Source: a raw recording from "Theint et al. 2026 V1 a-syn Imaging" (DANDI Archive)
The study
Lewy body dementias involve alpha-synuclein aggregates in cortical neurons and impaired visual perception. The authors inject primary visual cortex (V1) of Thy1-jRGECO1a mice with alpha-synuclein pre-formed fibrils, which seed aggregates, or a control solution, then image them awake over months to test effects on spontaneous and visually evoked activity.

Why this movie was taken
It is one of many recordings, not chosen for what it shows. Mouse 301, awake and head-fixed, 3 months after injection; whether fibrils or control is not stated. Two-photon imaging of upper-layer V1 through a cranial window. jRGECO1a is a red calcium indicator that brightens when neurons fire; aggregates are not reported. Left: fluorescence. Right: same field, rise above each pixel's 30th percentile (dF/F, black 0% to white +72%), smoothed; faint flickering grain is photon noise. Pixels 1.1 µm. 150 frames, 0 to 59.6 s, each averaging 4 raw frames taken at 10 Hz, so about 0.4 s apart. Frames were rigidly aligned; motion in depth remains and bleaching is uncorrected. By protocol, gratings in one of 8 directions were shown to the opposite eye for 1 s, with 3 s gray between; onsets and directions are unknown.

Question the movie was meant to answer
Which cells or regions change in fluorescence during grating presentation, when, and are changes shared across the field?

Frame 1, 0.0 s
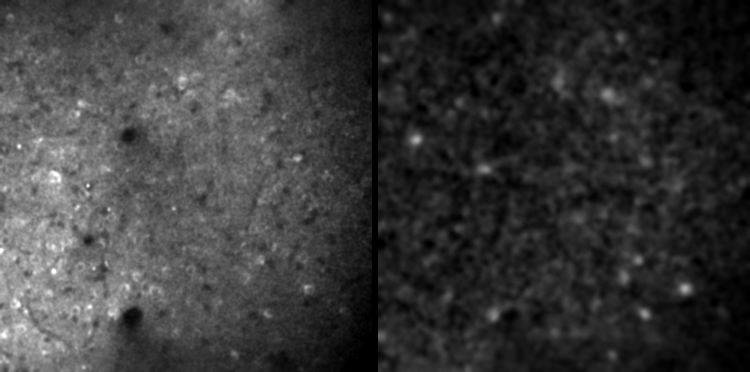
These are layer 2/3-type excitatory neurons of V1 in an awake mouse, set in dense neuropil of dendrites and axons. The Thy1 promoter drives jRGECO1a mainly in projection neurons. Many somata appear as rings, because the sensor fills the cytoplasm and is largely excluded from the nucleus. The round dark holes are probably penetrating vessels, which hold no sensor and absorb light; the steady bright specks are probably sensor stored in lysosomes, as known for jRGECO1a (PMC4846379, PMC6181368), and say nothing about aggregates.

When a neuron spikes, calcium enters through voltage-gated channels and binds the sensor, which brightens quickly. It also fades fast: in V1 of lightly anaesthetised Thy1-jRGECO1a mice the signal halves in about 0.11 to 0.18 s after a response (PMC6181368), less than one frame here. In mouse V1, neighbouring neurons prefer different orientations, so each grating should recruit a scattered subset, while arousal or running can modulate many cells together. The recording tests which pattern appears and, across the study, whether seeded alpha-synuclein alters it.

At the start, about ten soma-sized spots stand out, spread across the field, and the neuropil is already moderately raised, about 8% above its baseline. One active cell shows thin processes leaving its soma, probably calcium in proximal dendrites. Whether this is spontaneous activity or part of a grating response cannot be told, since stimulus times are unknown.

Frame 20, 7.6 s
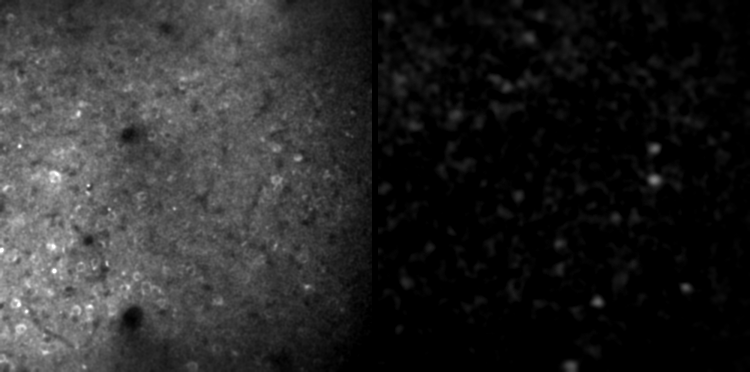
The network alternates between shared activity and near silence, with a largely different set of neurons leading each time. From 0.4 to 1.2 s neuropil calcium rises across the field, most on the vessel side, and a dozen or so somata brighten. The steady specks gain nothing while the tissue around them brightens, which points to calcium entry into many fine dendrites and axons rather than a change of illumination or focus. The vessels' darkness is weaker evidence, because the display damps dim areas. By 2.8 to 3.2 s the field is at its floor, as expected once firing stops and calcium is cleared.

A second activation builds from 4.0 s. It favours the region above the upper vessel at 4.8 s, peaks over the whole field at 5.6 s, and from 6.0 s persists mainly around the lower vessels, where two neurons become very bright, one at 6.0 s and one at 6.4 s. The second, near the small vessel, also fired at 1.2 s; the other did not. Two shared peaks about 4 s apart, with partly overlapping neurons, would fit gratings of different directions, but spontaneous or arousal-linked bursts fit too.

By 7.2 s almost every cell is silent, and at 7.6 s only a few stand out, mostly on the side away from the vessels.

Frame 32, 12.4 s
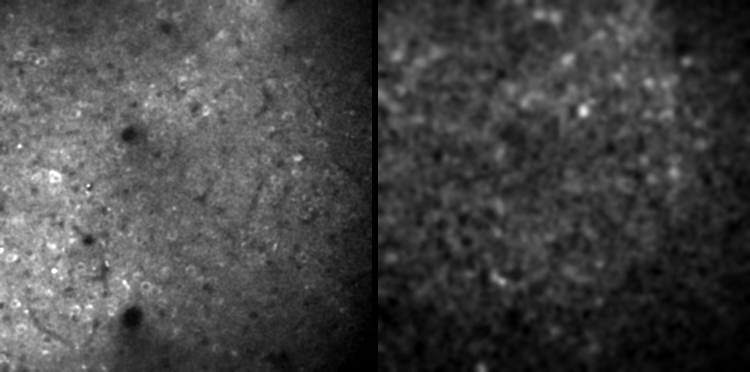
The cortical network passes through one full cycle of shared activity and silence and then enters the next abruptly. At 8.0 s neuropil calcium rises over most of the field, strongest in the upper half, and a second, more even rise follows at 8.8 s with a handful of bright somata. The signal then wanes, lingering around the lower vessels at 9.6 and 10.0 s, while two cells at opposite sides of the field fire strongly on their own at 10.0 s. At 10.4 s a neuron between the upper vessel and the upper edge fires, as it did at 6.4 s, after the shared rise has faded. By 10.8 to 11.2 s almost nothing stands above baseline.

A weak, local rise appears at 11.6 s in the corner farthest from the lower vessels, led by one bright soma. Both have dimmed by 12.0 s, so this was probably local firing rather than the front of a travelling wave. At 12.4 s neuropil jumps within one frame over most of the field, strongest in the upper half, with a different neuron brightest.

The shared rises near 1.2, 5.6, 8.0 to 8.8 and 12.4 s fit a grating every 4 s, but few cycles have passed and spontaneous bursts are not excluded.

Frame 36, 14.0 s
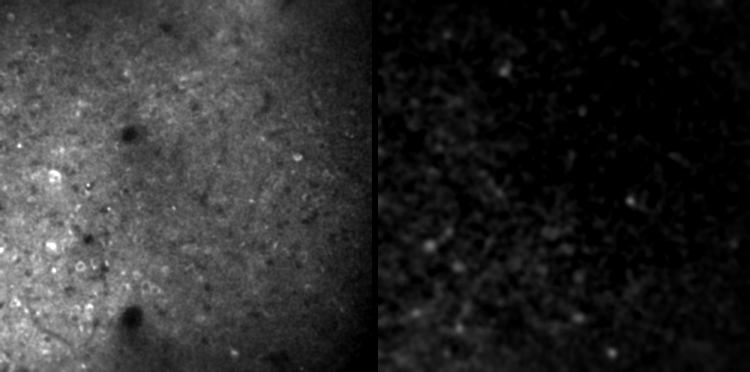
The population episode dies away by 14.0 s, but not smoothly. Neuropil calcium drops by 12.8 s, and the neuron brightest at 12.4 s dims within 0.4 s. At 13.2 s neuropil rises again and a different set of somata brightens, mainly beyond the upper vessel, with one very bright cell near the upper edge, which also fired at 1.2 s, and another near the field centre. A second volley within the same response would explain this. By 14.0 s the side away from the vessels is at its floor, with weak signal left mostly around the lower vessels.

The very bright cell nearly vanishes in 0.4 s. That is not too fast for the sensor: in Thy1-jRGECO1a mice the signal halves in under 0.2 s (PMC6181368), so a cell that stops firing should lose most of its signal between frames. The steady specks keep their brightness across this turnover, so different neurons firing in sequence explains it better than a shift of the imaging plane, although small depth movements cannot be ruled out.

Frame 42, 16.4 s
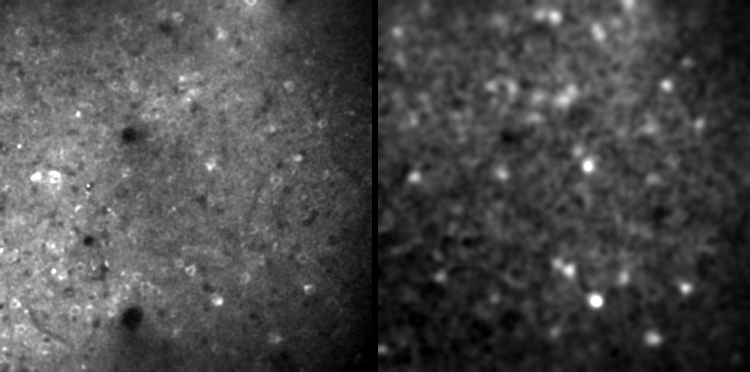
The cortical network falls almost silent, then rises abruptly in its strongest shared activation so far, slightly above that at 5.6 s. As the neuropil fades, a separate set of neurons fires around 14.4 s. It includes the cell near the small vessel and the one between the upper vessel and the upper edge, both of which also fired at 6.4 s after a shared rise had passed its peak. By 15.6 s only one small spot near the lower vessel stands clearly above baseline. By 16.0 s neuropil calcium has risen across most of the field along with a scattered set of somata. By 16.4 s the rise is stronger, especially in the upper half, and more neurons have joined, including a very bright one near the centre.

Several somata bright at 16.0 s, including a close pair, stay in place at 16.4 s, and the steady specks do not brighten with the field. That favours real firing over a change of focus.

Broad synaptic input, with each neuron firing according to its tuning, would explain scattered somata within shared neuropil. Coming about 4 s after the 12.4 s rise, this strengthens the grating interpretation, but an arousal-linked burst remains possible.

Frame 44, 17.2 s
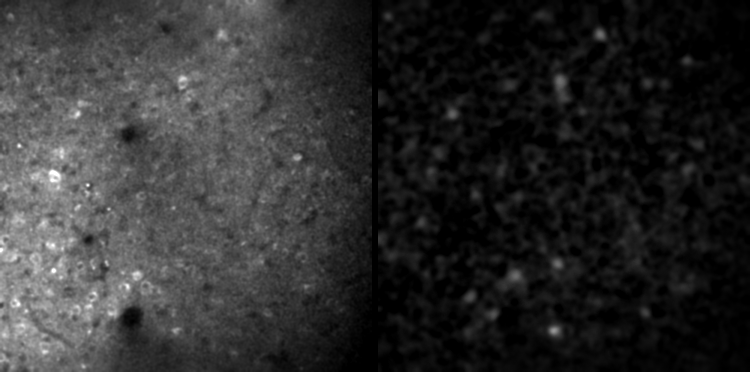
The shared activation ends within about a second of its start, and neurons drop out at different times. By 16.8 s neuropil calcium has fallen a little but stays raised across most of the field. The brightest neurons near the centre and toward the lower edge have mostly faded, while one near the upper edge, already active at 16.4 s, has become the brightest. By 17.2 s the neuropil is close to its baseline, that late cell keeps only a weak signal, and a few dim somata remain, several around and beyond the lower vessel.

Less synaptic drive and calcium clearance explain the decline, and its length suits a 1 s grating. The central cell loses nearly all its signal in 0.4 s, which is what this sensor should show when firing simply stops, since in Thy1-jRGECO1a mice it halves in under 0.2 s (PMC6181368). The frames therefore follow the end of firing quite closely, and the staggered fading probably reflects neurons that stop at different times, for example with different response durations.

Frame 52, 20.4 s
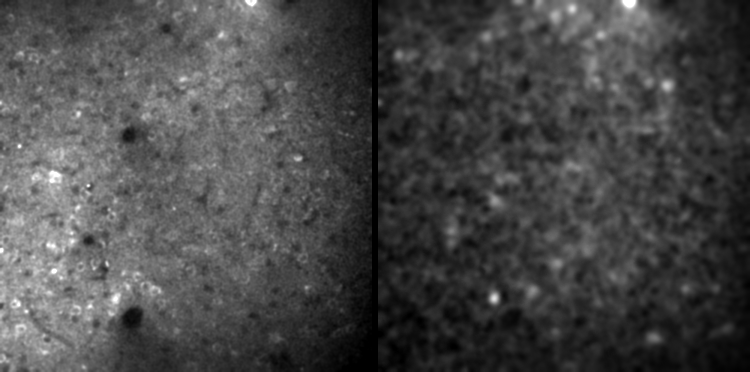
The network goes quiet, then enters another broad activation about 4 s after the last. Neuropil calcium rises weakly at 17.6 s, while two neurons beyond the upper vessel that take part in the shared rises brighten once more. By 18.4 s those two have faded and a scattered set of other somata is active with little shared signal. This set is partly familiar: the neuron between the upper vessel and the upper edge fired at 6.4, 10.4 and 14.4 s, and now fires again. Such firing, roughly 2 s after each shared rise begins, would suit neurons driven by the end of a grating better than random spontaneous activity. Almost the whole field is at its floor by 19.2 s.

Neuropil begins to recover at 20.0 s, mainly on the side away from the vessels, and is raised nearly everywhere at 20.4 s. It is strongest near the upper edge, where one neuron becomes extremely bright; its own dendrites or out-of-focus light may add to that local signal. Another neuron fires beside the lower vessel.

The broad rises near 8.0, 12.4, 16.4 and 20.4 s match the grating cycle well, making visual drive the likeliest cause, although stimulus onsets remain unknown.

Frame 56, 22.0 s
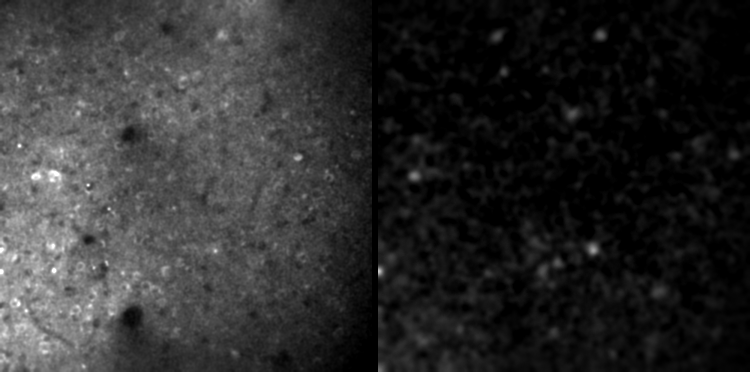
The shared activation wanes over about 1.5 s in two steps, while different neurons stay active for different times. Neuropil calcium drops between 20.4 and 20.8 s, rebounds at 21.2 s, now slightly stronger in the lower half, then sinks to near its floor by 22.0 s, with a faint remainder mainly in the lower half. A similar second volley followed the 12.4 s rise. The neuron at the upper edge is still bright at 20.8 s, weak by 21.2 s and gone soon after, as expected when firing stops and calcium is cleared. Its neighbour toward the interior stays above baseline throughout, suggesting continued firing.

Two neurons near the edge farthest from the vessels and one beside the large lower vessel brighten at 21.2 s, persist at 21.6 s and largely disappear at 22.0 s. They are probably driven late in the same stimulus. At 22.0 s another set begins, including a neuron in the lower half that fired at 18.0 to 18.4 s, about 4 s earlier. The handover from one set to the other thus follows the same order as in the previous cycle, which a chance shift of the imaging plane would not readily produce.

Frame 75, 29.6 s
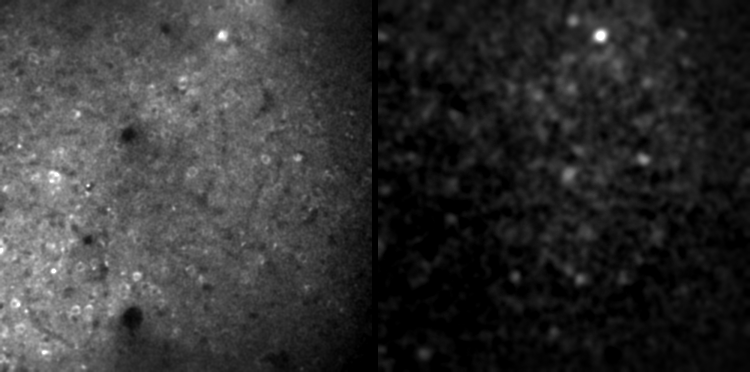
The network keeps the 4 s rhythm through this interval, though shared rises grow less even. A set of neurons fires as the last response ends at 22.4 s, including the cell between the upper vessel and the upper edge, for the fifth cycle running. After silence from 22.8 to 23.6 s, neuropil calcium rises broadly at 24.0 s, dips, and rises again at 24.8 s. It then falls, and by 26.4 s the neuron near the small vessel is very bright with little shared signal.

At 27.2 s several neurons near the vessels brighten strongly while the neuropil is low. Two of them, by the upper and lower vessels, were weakly active at 23.2 s, 4 s earlier, so they probably follow the stimulus cycle late in its gray period, although spontaneous firing is possible.

The next shared rise is late: the field is quiet from 28.0 to 28.8 s and brightens at 29.2 s, mainly in the upper half. A neuron near the upper edge is very bright at 29.2 and 29.6 s. A weaker or slower response to that grating direction could explain the delay. The return of familiar neurons at matching phases supports visual drive more firmly than neuropil alone.

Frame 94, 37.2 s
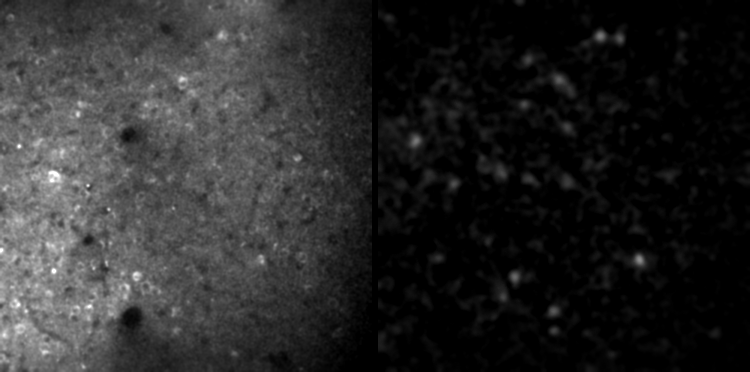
The cortical network continues with weaker shared activity that still returns about every 4 s. Neuropil calcium falls from its 29.6 s level and stays low until it rises across the field for a single frame at 32.4 s. It falls again, with only a faint rise at 33.6 s, and is near the floor by 34.8 s. It then rises modestly nearly everywhere at 36.0 s and more strongly, almost only in the upper half, at 36.8 s, before sinking by 37.2 s.

Individual neurons repeat at this interval too. Two neurons on the side of the field beyond the vessels are bright around 32.0 s, inconspicuous at 33.6 and 34.8 s, and bright again at 36.0 s. The neuron beside the upper vessel fires at 31.2 and 35.6 s, again shortly before the shared rise, having fired at 27.2 s. The upper-edge neuron seen at 29.6 s returns with the 36.8 s rise and persists weakly at 37.2 s.

These returns suit input timed by the gratings. The weaker neuropil could reflect directions to which this patch responds poorly, adaptation, or lower arousal; none is reported here.

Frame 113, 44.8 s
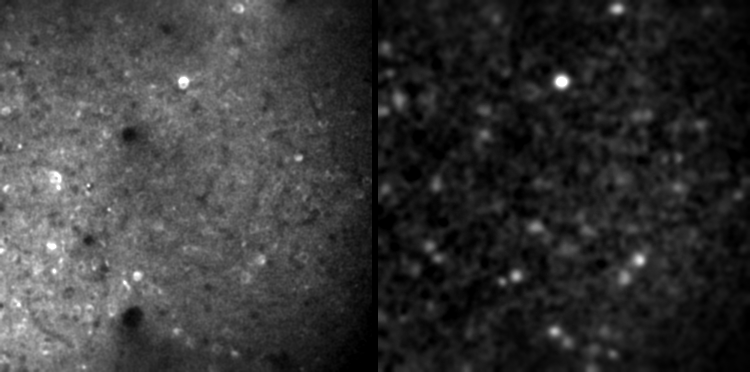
Shared activity reaches its weakest point, then builds again. At 38.0 s neuropil calcium rises mainly in the lower half, with several bright neurons there, and the field is near its floor from 38.4 to 40.0 s. A brief rise confined to the upper half follows at 40.4 s. After a frame of near-total silence at 41.2 s, a broader rise appears at 41.6 s and is gone by 42.0 s. These fall where the 4 s cycle predicts a response, but few of the neurons that usually join shared rises take part. A non-preferred direction or low arousal could explain the poor response.

At 43.2 s the neuron beside the upper vessel and one beside the large lower vessel fire strongly together, as they did at 27.2 s, while neuropil stays low. The first remains bright through 44.0 s and fades by 44.8 s. By then neuropil is raised across nearly the whole field, though less than at 24.8 or 32.4 s, and a different cell in the upper half, also very bright at 1.2 s, leads. Two other neurons active at 37.2 s, one above the large lower vessel, are bright again.

The 44.8 s rise also fits the grating cycle.

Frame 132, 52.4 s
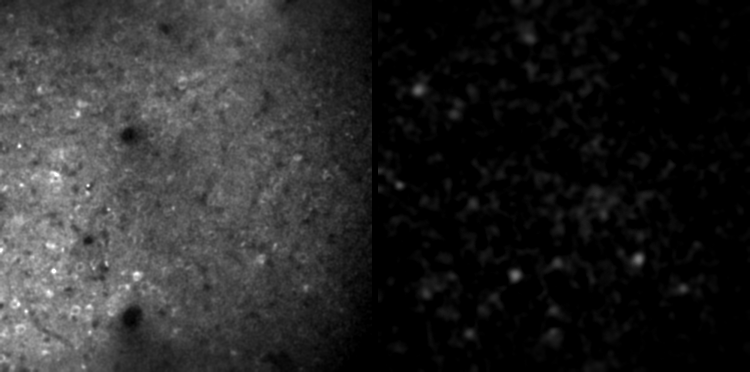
The cortical network finishes one cycle-timed activation, then enters a longer one that does not fit the cycle. Neuropil calcium peaks at 45.2 s and declines by 46.0 s, lingering mainly in the lower half, where two neurons near the lower vessels fire. At 46.4 s the small-vessel neuron becomes very bright, at the same late phase as at 6.4 and 26.4 s, and neuropil rises again. It then stays raised until about 48.4 s, longer than any earlier episode. At 47.2 s a neuron beside the upper vessel and one at the field edge lead. From 47.6 s the leader of 44.8 s and a neuron near the field centre return; both were also bright at 1.2 s. Such a sustained return of one set, out of step with the gratings, suggests an arousal- or movement-linked state added to visual drive.

The field is at its floor at 49.6 s. A different set fires at 50.0 s, including the lower-half neuron of 18.4 s. At 51.2 s the field is about as quiet as at 15.6 and 41.2 s. Neuropil rises moderately in the upper half at 51.6 s and more evenly at 52.0 s, then fades by 52.4 s, when two neurons from 44.8 s are active.

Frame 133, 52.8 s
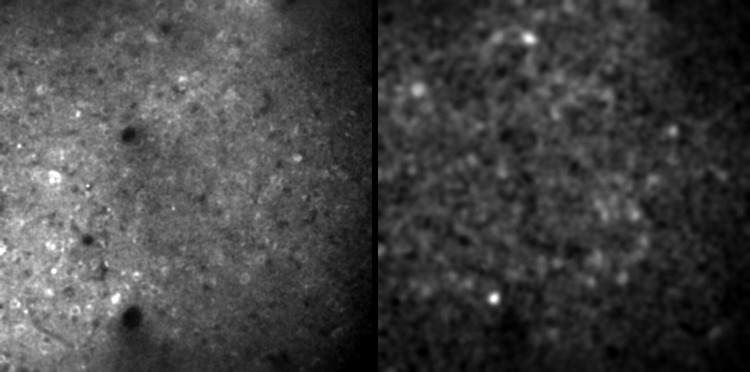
The cortical network enters another shared activation within 0.4 s, after a weaker rise at 51.6 to 52.0 s had faded. Neuropil calcium rises strongly across most of the field, most on the upper, vessel side. The steady specks do not brighten with it, which supports calcium entry into many fine processes, as expected if broad synaptic input arrives.

Somata respond individually. A neuron near the upper edge brightens strongly from a weak signal, and another in the upper half, already active at 52.4 s, stays on through the transition, so local firing preceded the shared rise. A third neuron, just beside the large lower vessel, goes from inconspicuous to one of the brightest cells; it also fired at 20.4 s.

Two neurons in the lower half lose most of their signal in the same 0.4 s. The sensor is fast enough for this if they simply stop firing, so one set probably gives way to another as the new input arrives.

Coming 8 s after the 44.8 s activation, this fits two grating cycles, although arousal may still add to it.

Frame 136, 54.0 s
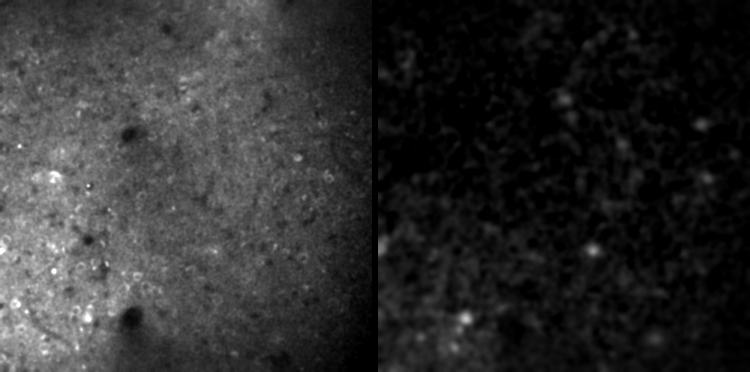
The shared activation lasts about 1.2 s and then collapses, with neurons recruited at different times within it. Neuropil calcium peaks across the field at 53.2 s and by 53.6 s has fallen in the lower half while it stays raised in the upper half. The early upper-edge neuron is weaker by 53.2 s and gone by 53.6 s. Three others, one in the upper half near the centre and two toward the side away from the vessels, are already moderately bright at 53.2 s, peak at 53.6 s and remain faintly visible in place at 54.0 s. Their shared rise and fall favours real late firing, probably reflecting different response latencies or recurrent input.

By 54.0 s neuropil is near its floor in the upper half, with a weak remainder mainly around the lower vessels. The duration suits a 1 s grating, and a field-wide drop within 0.4 s is what this fast sensor should report when the drive ends. New cells are already active, including one beside the large lower vessel and a lower-half neuron that fired at 18.4 and 50.0 s, so the set that follows the response is starting on schedule.

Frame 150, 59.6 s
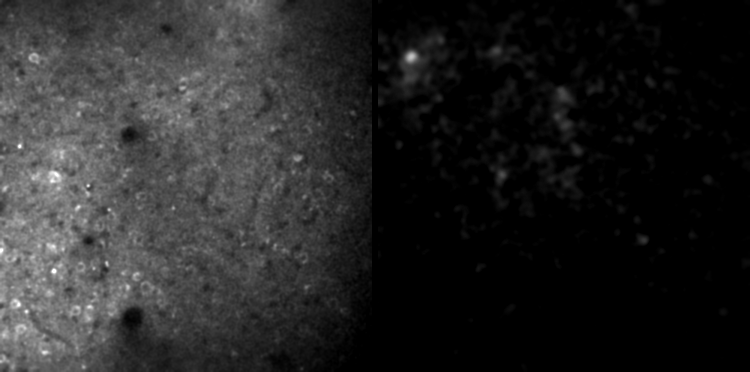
The cortical network completes one more cycle before the recording ends. At 54.4 s a scattered set of neurons fires as the previous response fades, and at 54.8 s one near the field centre fires nearly alone. After silence at 55.2 s, neuropil calcium rises across most of the field for a single frame at 55.6 s, with a neuron near the upper edge very bright, and is at its floor again at 56.0 s. It then stays moderately raised from 56.4 to 57.6 s. The same upper-edge neuron, which also fired in several earlier shared rises, is bright throughout, while a dimmer one along that edge and another to the side of the upper vessel also stay active in place.

From 58.0 s the signal wanes, and a neuron by the small vessel fires strongly at 58.4 and 58.8 s, at the same late phase as at 6.4, 26.4 and 46.4 s. The field is silent at 59.2 s; at 59.6 s a different neuron leads, with weak neuropil signal only in the upper half. The resting level has not fallen since about 10 s, so bleaching does not explain this quiet.

The timing again fits the grating cycle. Nothing here reveals whether fibrils were injected.

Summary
Excitatory neurons in upper-layer V1 combine shared synaptic input with their own tuning. Firing opens calcium channels, jRGECO1a brightens, and in Thy1 mice the signal halves in under 0.2 s once firing stops (PMC6181368), so even one-frame falls can be real. Here the network runs on a 4 s rhythm throughout. Shared rises of neuropil, with a scattered set of somata, come near 1.2, 5.6, 8.0, 12.4, 16.4, 20.4, 24.8, 29.2, 32.4, 36.8, 41.6, 45.2, 53.2 and 57.2 s, often in two volleys. They weaken between about 28 and 42 s. As each rise fades, a second set of neurons fires, about 2.4 s into the cycle, before near silence. A longer activation from 46.4 to 48.4 s breaks the rhythm. Steady, probably lysosomal specks do not brighten with the field and in-plane drift is tiny, so calcium entry explains the changes better than illumination or focus, though small depth shifts remain possible. The resting level does not fall after about 10 s.

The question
The movie answers much of it. Two things change: neuropil, usually across the whole field and often strongest in the upper half, and scattered somata. Both follow the 4 s grating cycle: field brightness has its strongest rhythm at exactly one cycle per 4 s, and about 30% of some 180 active spots lock to it. Three grating recordings from other mice show the same rhythm, whereas two dark-screen recordings of this mouse do not (at most 1% of spots). Visual drive is therefore strongly supported. One group of about twenty somata is active from roughly 0.4 to 1.6 s of each cycle, with the neuropil, and a second of similar size peaks near 2.4 s. Gratings probably begin near each multiple of 4 s, but onsets are not recorded. Responses vary: that near 40 s is weak, and the activity at 46.4 to 48.4 s is off the cycle. Direction tuning and any effect of fibrils cannot be judged.

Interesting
1. A second set of neurons fires after the shared response, for instance at 6.4, 10.4, 14.4, 18.4 and 22.4 s, while neuropil falls. Phases measured in the first 30 s predict those in the last 30 s for about three quarters of locked cells. Offset responses would explain it. Neurons merely silenced by a grating, as described in mouse visual cortex (PMC11015011), should stay on through the gray period, but these fade by about 3.2 s. Confidence in the timing is high, in the cause moderate. Recorded stimulus times and gratings of varied duration would test it.

2. One group is very active at 0.8 to 1.6 s and again from 44.8 to 49 s, including a neuron near the field centre that is bright almost only then. Running or arousal could add this activity to visual drive. Confidence is low to moderate, since only two episodes were seen. Tracking running and pupil would test it.

3. One ring-shaped soma on the vessel side stays bright in fluorescence throughout, and its modest changes, up to about 22%, follow the surrounding neuropil. High sensor expression, raised resting calcium or steady firing could explain it. The steadiness is fairly clear; the cause is not. Lifetime imaging with a calibrated calcium sensor, or targeted recording, would separate these.

